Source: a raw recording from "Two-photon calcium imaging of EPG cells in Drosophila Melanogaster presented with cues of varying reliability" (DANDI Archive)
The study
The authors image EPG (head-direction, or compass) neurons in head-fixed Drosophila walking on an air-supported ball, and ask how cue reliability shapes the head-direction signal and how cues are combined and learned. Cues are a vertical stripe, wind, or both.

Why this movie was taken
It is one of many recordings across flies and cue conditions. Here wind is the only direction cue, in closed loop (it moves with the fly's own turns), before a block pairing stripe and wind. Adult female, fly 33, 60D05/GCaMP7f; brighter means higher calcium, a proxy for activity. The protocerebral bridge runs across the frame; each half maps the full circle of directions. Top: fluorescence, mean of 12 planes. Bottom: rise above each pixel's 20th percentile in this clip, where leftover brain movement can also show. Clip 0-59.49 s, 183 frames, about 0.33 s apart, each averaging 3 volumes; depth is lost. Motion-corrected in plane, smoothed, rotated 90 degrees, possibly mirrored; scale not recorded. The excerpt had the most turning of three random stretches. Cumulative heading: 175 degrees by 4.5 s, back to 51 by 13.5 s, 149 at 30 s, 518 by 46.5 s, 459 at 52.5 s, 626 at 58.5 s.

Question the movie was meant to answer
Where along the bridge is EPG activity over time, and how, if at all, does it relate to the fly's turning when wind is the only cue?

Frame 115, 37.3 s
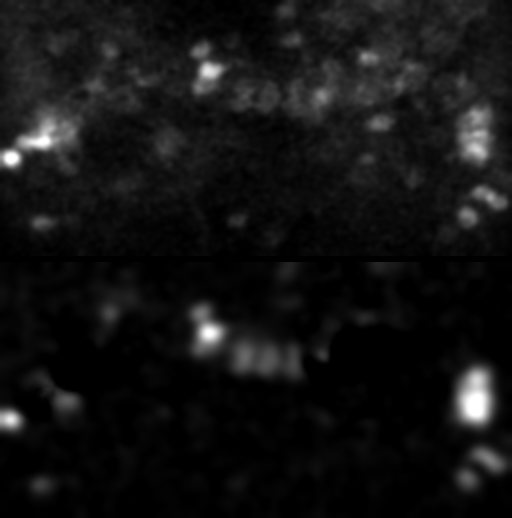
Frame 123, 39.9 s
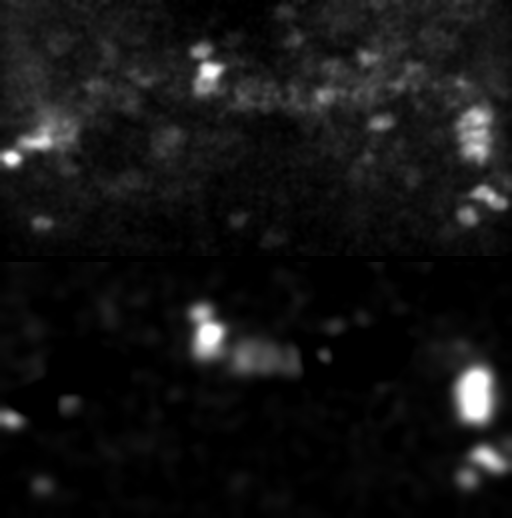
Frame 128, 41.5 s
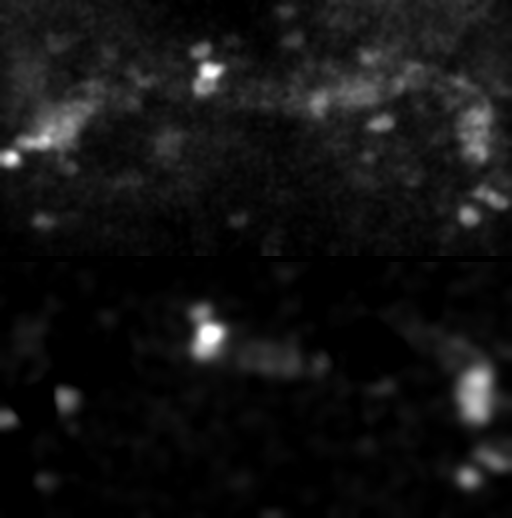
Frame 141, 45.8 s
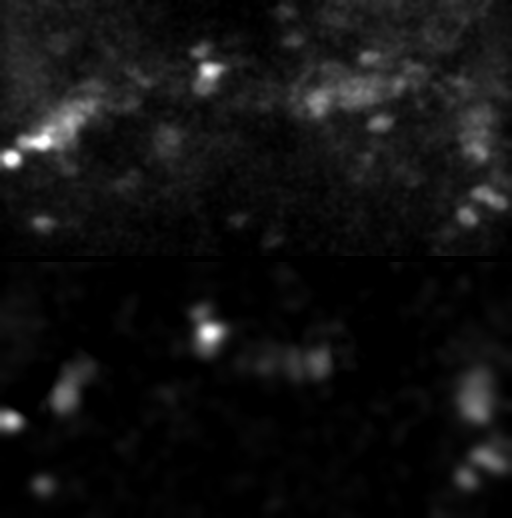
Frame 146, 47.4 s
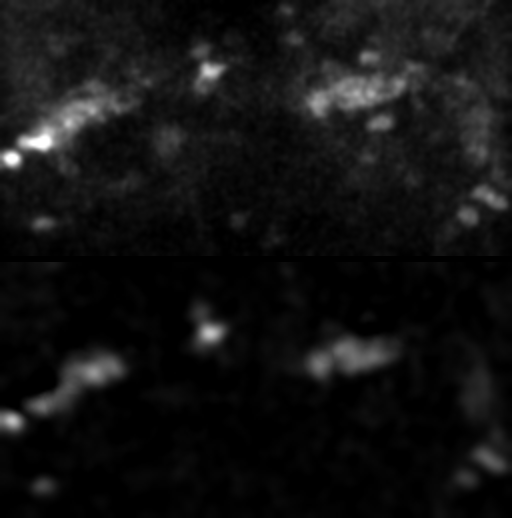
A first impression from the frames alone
The EPG bump may have skipped the completed lap, going back the short way while the fly went forward. Seen: at 38.9-40.5 s the bump sits on the far outer and near-midline glomeruli. By 45.8 s it lies on the core's midline side, and by 47.4 s it fills the core. Between these, the outer part of the core stays dark and the stretch between core and far outer patch shows only a faint fringe. Background: heading rose from 254 degrees at 37.5 s to 518 at 46.5 s. Forward rotation would have carried the bump through the core's outer part. What is most visible is activity spreading from the near-midline group back into the core's midline side. Inference: the bump may have moved roughly 100 degrees backward rather than about 260 forward, and still landed at the expected offset. If so, integrated self-motion alone would not explain the landing, and an outside cue such as wind (or coincidence, or a preferred network site) would be needed. This makes the episode the best place in the clip to look for a wind contribution. Against it: raw fluorescence rose in the inner core and the first half's outer-to-middle glomeruli at 41.5 s, so a fast, poorly reported forward sweep remains possible.

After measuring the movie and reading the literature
Fly compass spot splits instead of circling
In one fly, twice (once with wind only, once with wind and a stripe), the bright spot in the brain compass did not visibly circle on with the fly's turn but split into two patches for about five seconds and then settled near the expected place; why it did so was not tested.

What could not be tested comes first: no file here has the air off, heading is given every 1.5 s, and volumes are projected and averaged. The role of wind and the mechanism are therefore untested. The count is two events in one fly.

Compass (EPG) neurons carry an activity bump that should circle the bridge as the fly turns. The reader suggested that in one near-lap it went back the short way. I built bridge kymographs from fluorescence.

Seen in this clip: before the turn (287 deg at 39 s, 413 at 40.5 s) activity sat on the far outer and near-midline glomeruli. The forward shoulder then reached its clip maximum (0.67-0.97), a nudge the right way. Next the core's midline edge lit while its outer part stayed at 0.13-0.14 of range; simulated sweeps at 84-150 deg/s predict 0.44-0.77, but faster ones are not excluded. The backward route was also low at onset (L20-50 at most 0.02; saturation limits it) and recovered later, so some backward movement is possible. Two patches then coexisted over frames 128-144. Held-out glomeruli favour two states in 18 of 19 frames, or 15 of 19 with the clip's end left out; early frames gain little.

The landing is less impressive than proposed. The offset was about 174 deg off at 41.8 s, and about 79 deg of the closure before 45.1 s was the fly's own turn. Offsets earlier in the clip ranged from +95 to -70. The core is the favourite site.

The event repeats in the same fly with stripe and wind: two patches at frames 134-148, a return near the earlier offset, and an ordered march against the fly's turn. That march fits the reader's backward movement better than my jump, but vector length fell to 0.04 and winding was undecided. The turn before it was slow, so fast turning is not needed, and a stripe was present, so wind alone is not needed. A similar weak two-patch state at frames 180-183, with the fly nearly still, also argues against a special link to laps. Two other flies opened made no lap.

Motion or focus is unlikely. Projection and averaging could make rapid alternation look like coexistence, and dim glomeruli make crossings look abrupt; they do not easily give a 5 s state in both halves.

The source paper reports session-level offset, width and amplitude; I found no two-patch or lap analysis in what I read. The nearest opened fly paper, PMC5440168, already reports drift and shifts. What is left as new is two natural, cue-present examples in one fly.

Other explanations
1. Smooth short-way-back rotation, the reader's proposal (about 20 %). For: 83 % of jittered decodings wind backward; late recovery of L20-50 and L50-75; ordered backward march in the repeat. Against: core edge lit while L20-50 was at baseline; vector length about 0.2 makes winding ill defined; both patches coexist.

2. Fast forward sweep, unresolved (about 10 %). For: forward shoulder blip, 0.33 s frames. Against: simulated sweeps at 84-150 deg/s predict 0.44-0.77 of full response in outer core, observed 0.13-0.14; at 300 deg/s and above 0.33-0.42, where 0.33 comes from the assumed end position, so very fast sweeps are not excluded. The shoulder can report in this fly (dF/F 1.1-1.9 in the repeat clip). Decay cannot last 5 s.

3. Preferred core site, or chance plus the fly's own turning (about 15 % as the whole account; compatible with the leading one). For: most used site; state also seen at f180-183 without a lap. Against: position returned near its earlier offset in both events, but with only 2 events this is weak.

4. Motion, projection or uneven labelling (about 5 % as whole cause). Halves change together and landmarks are stable. Averaging 12 planes and 3 volumes loses depth and can make a rapid alternation between two sites look like coexistence within a frame, though not the gap between patches over 17 frames; dim stretches exaggerate jumpiness.

5. Heading record or unwrapping error (below 5 %). Only 1.5 s samples; alternative unwrappings do not match the slow shift.

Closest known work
Nearest opened: PMC5440168 (passages opened; Turner-Evans 2017). Same: EPG activity follows heading with drift and 'larger, low frequency shifts'. Differs: darkness, and the passages read have no two-patch episode during a lap. Left as new: two multi-second two-patch episodes in one fly during closed-loop cues with no imposed shift, each ending near the earlier offset.

PMC12321575 (opened, source): same flies and set-up; reports offset spread, not the path of the bump.
PMC10060160 (passages opened; mouse): resets after imposed visual cue shifts, reset speed related to network gain; different animal and trigger.
PMC9584540 (passages opened; theory): multi-bump attractors; describes single bump in Drosophila.
PMC13450861 (passages opened; model): fluctuating bump under uncertainty.
Kim et al. 2017, not opened (seen as a reference in PMC9584540): from memory, optogenetic stimulation makes the bump jump or flow; a lead only.
PMC7507644 and PMC8356802 were tried and are not in the open collection.

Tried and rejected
PVA winding as proof: rejected, vector length 0.17-0.33 here and 0.04 in the repeat, where jittered decodings split 46/54.

My earlier wording that mixtures fit 'two to four times better' throughout: withdrawn. It holds for parts of f134-144 only; f128-132 gain 1.3-1.4 times and f124-126 none. Best single matches for f126-132 are f179-183, themselves partly mixed.

Fast turn as the trigger: dropped as a general cause, since the repeat followed a slow turn.

Wind as the corrector: untestable here.

L20-50 as a quantitative signal: limited by saturation.

rec_15981970 and rec_15982008: no laps and weak bridge stretches, not used as negatives.

